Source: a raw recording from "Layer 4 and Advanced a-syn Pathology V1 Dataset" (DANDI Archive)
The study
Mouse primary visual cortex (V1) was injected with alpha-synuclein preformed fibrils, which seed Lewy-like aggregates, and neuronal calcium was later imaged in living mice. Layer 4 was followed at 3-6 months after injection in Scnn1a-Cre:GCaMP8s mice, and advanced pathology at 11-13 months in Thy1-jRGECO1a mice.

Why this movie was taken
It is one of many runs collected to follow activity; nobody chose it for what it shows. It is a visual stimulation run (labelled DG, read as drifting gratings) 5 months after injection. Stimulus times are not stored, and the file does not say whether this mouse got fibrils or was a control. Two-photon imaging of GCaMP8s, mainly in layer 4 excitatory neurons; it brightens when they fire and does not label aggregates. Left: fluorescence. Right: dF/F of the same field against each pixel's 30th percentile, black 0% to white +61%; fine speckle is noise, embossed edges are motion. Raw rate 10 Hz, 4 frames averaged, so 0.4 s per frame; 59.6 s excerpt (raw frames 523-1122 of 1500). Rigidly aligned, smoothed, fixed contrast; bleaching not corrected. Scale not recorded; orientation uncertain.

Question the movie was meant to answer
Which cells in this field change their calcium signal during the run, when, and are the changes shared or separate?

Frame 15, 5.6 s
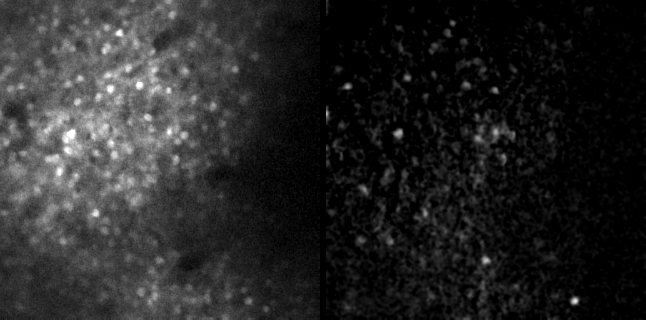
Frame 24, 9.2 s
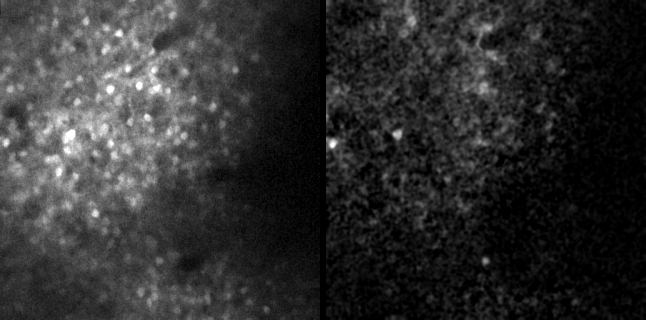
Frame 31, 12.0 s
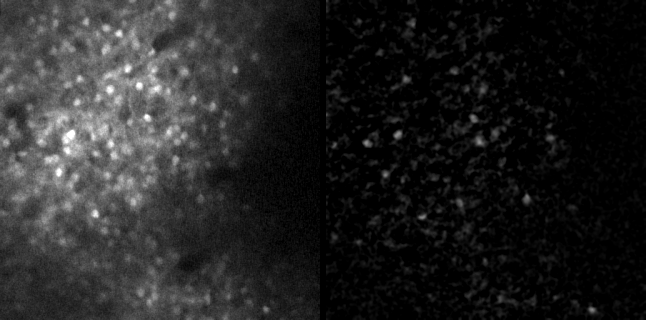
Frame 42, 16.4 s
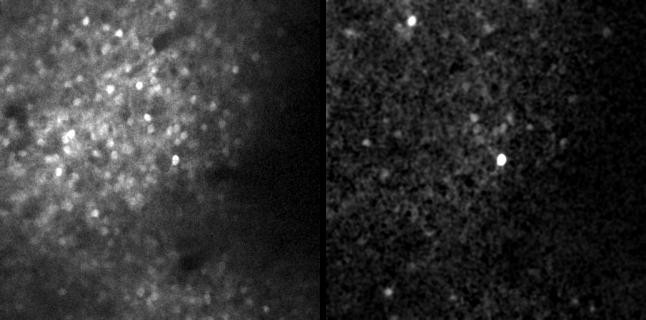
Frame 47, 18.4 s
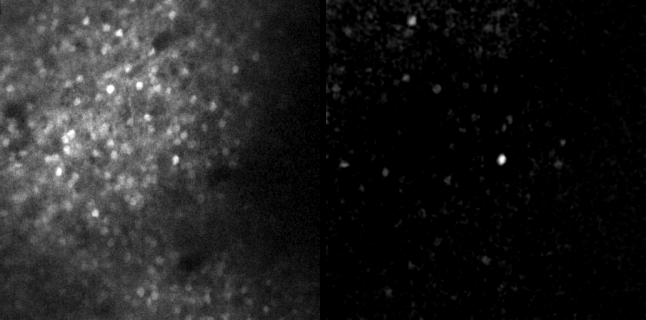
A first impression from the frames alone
Sudden field-wide dimmings may occur at a preferred phase of the four-second cycle. Seen, using times already noted: the losses at 5.6, 14.0, 18.4, 30.4, 34.4, 38.4, 46.0, 49.6 and 54.0-55.2 s all fall about 1.6-3.2 s into a 4 s cycle counted from 0.0 s. Those at 12.0, 25.2 and 59.6 s do not. The corner neuron's peaks fall mostly at 0.8-1.2 s, so many dimmings follow its preferred phase by 1-2 s. The notes treat the losses as unexplained nuisances. Established: sensory stimulation increases local blood volume within a second or two, and blood absorbs visible light; animals can also move in time with stimuli. Inference: the losses may be stimulus-linked absorption, movement or a focal shift. The abruptness, and the roughly 17% size at 54.8 s, favour movement or an optical cause over blood alone. If locked, the dimming would bias dF/F after each response and could itself create apparent correlations or a 0.25 Hz component.

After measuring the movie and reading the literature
Whole-field brightness may follow a four-second rhythm
In five grating-run movies from three mice the whole picture tends to brighten and fade by about 2% every four seconds, and the larger dimmings in this movie tend to fall in the fading half; the cause (background nerve activity, blood, or both) was not settled, and one spontaneous movie was too insensitive a control to rule the rhythm out there.

What is missing comes first. There is no stimulus log, no calcium-insensitive marker and no vessel measurement, so stimulus locking and its cause are inferred. The one spontaneous movie lacks the rhythm, but a planted 2% rhythm would be detected there at only 44% of phases, so it is a weak control.

The reader noticed that many field-wide dimmings fall at a preferred point of a four-second cycle. For the larger dips this holds modestly. The 15 troughs below -3% have R=0.44 (surrogate p=0.034), and the five below -7% all lie at 2.0-2.8 s (p=0.033), but the ten below -5% give p=0.11. Including every shallow trough, the test fails (p=0.21). The folded field swings from +3.0% to -2.8%.

The underlying rhythm repeats better than the dips. A 0.25 Hz excess appears in 5 of 5 grating movies from three mice, 3 of 5 significant alone, combined p=1e-4, and survives a different detrending. Dip preference reaches p<0.05 in 2 of 4 other grating movies. Phases counted from recording start agree across movies (R=0.80, p=0.033), though clip timing makes that test narrow. The rhythm carries only 8-15% of the brightness variance. Removing it leaves the dips but largely removes their phase preference. Frame averaging would need implausibly strong breathing to fake it.

The reader favoured movement or optics. In this movie residual shifts do not follow brightness, cells stay in focus through the -16% event, falls are no faster than rises, and the uniform fraction argues against monitor light. Without a depth reference, axial movement cannot be fully excluded.

For the whole fluctuation, a neural source fits: the field is brighter when somata fire in 6 of 6 movies, bright somata change less than neuropil in 6 of 6, and some drops are regional. For the locked part it is less clear. Its soma/neuropil ratio leans towards gain but does not differ from neighbouring frequencies, and somatic events are not phase-locked. I put neural ebb at about 50% and blood absorption at 35%. The corner neuron is truly rhythmic.

Nearest known is coherent grating-evoked neuropil in V1 (PMC5519560); grating-linked dimming of GFP is also published (PMC12119086). What is new is only this instance. Its use is a caution: a shared 2% rhythm can create apparent correlations (inference). It says nothing about synuclein, since treatment is unrecorded.

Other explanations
1. Blood-volume absorption (about 35% as main cause of the locked part). For: uniform locked fraction including dim areas; trough about 1.5 s after the corner cell's peak; somata fail to lock; gratings lower two-photon GFP fluorescence in V1 L2/3 and L5 (PMC12119086). Against: no consistent later dip after somatic events; vessel/surround ratio has no consistent lagged relation to g (too coarse to decide); 16% with 1.6 s recovery is implausible for blood alone (inference). Vessel widths were not measured.

2. Lateral motion (<5%): no relation in the main movie. Only residual motion after alignment is testable.

3. Axial shift (about 5%; more for single events): structural contrast rises in dims (r=-0.39) and cells stay in focus. Against my dismissal: contrast correlates with g at -0.72 in rec_16238892 and -0.83 in the spontaneous movie, and frame correlation has a 0.25 Hz ratio of 3.6 in rec_16239054. No z reference exists.

4. Additive monitor light (<5%): would be several-fold larger in dim areas; it is not.

5. Chance (about 10%): modest in single movies; 5/5 and Fisher p=1e-4 combined. Coherent sum phase-random p=0.03.

6. Fibril pathology: untestable, treatment unrecorded.

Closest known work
Nearest: PMC5519560 (passages opened): grating-evoked neuropil in mouse V1 L2/3 is strong, more reliable than somata and coherent to at least 200 um. Same: shared neuropil modulation in grating runs. Differs: L2/3, OGB/GCaMP6s, known stimulus times.

PMC12119086 (passages opened): gratings lower GFP fluorescence in two-photon V1, attributed mainly to haemodynamic occlusion; no stimulus-driven motion. Differs: calcium-insensitive GFP, L2/3 and L5, 1-8 s gratings.

PMC11023696 (passages opened): 0.25 Hz oscillating stripes entrain vasomotion at 0.25 Hz. Differs: wide-field/photometry, TexasRed/autofluorescence, absent in untrained mice.

PMC8643497 (passages opened): cortical calcium imaging in a fibril-seeded mouse; no global dimming in the passages returned.

Left as new: only the instance, a roughly 2% 0.25 Hz whole-field rhythm in layer 4 GCaMP8s runs of this dataset.

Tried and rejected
Plain Rayleigh on all troughs: not significant in main (p=0.21), significant in rec_16238904 (p=0.0014). Block-shift dip p values: replaced by weaker surrogate values. Spontaneous movie as clean negative: withdrawn after planting a 2% rhythm, found at only 44% of phases. Soma/neuropil ratio of the locked part as gain-versus-additive test: uninformative against neighbouring bins. Harmonics: no consistent pattern. Locked somata after subtraction: rejected, residuals anticorrelate with g. Somatic onset phase: null, few events. Vessel ratio: too coarse. Coherent sum: 0.25 Hz largest, 13.7 versus 6.8 next, p=0.03, but 6.4 with one movie per mouse. Positive control: the 0.25 Hz ratio detects the corner neuron at 10.6.

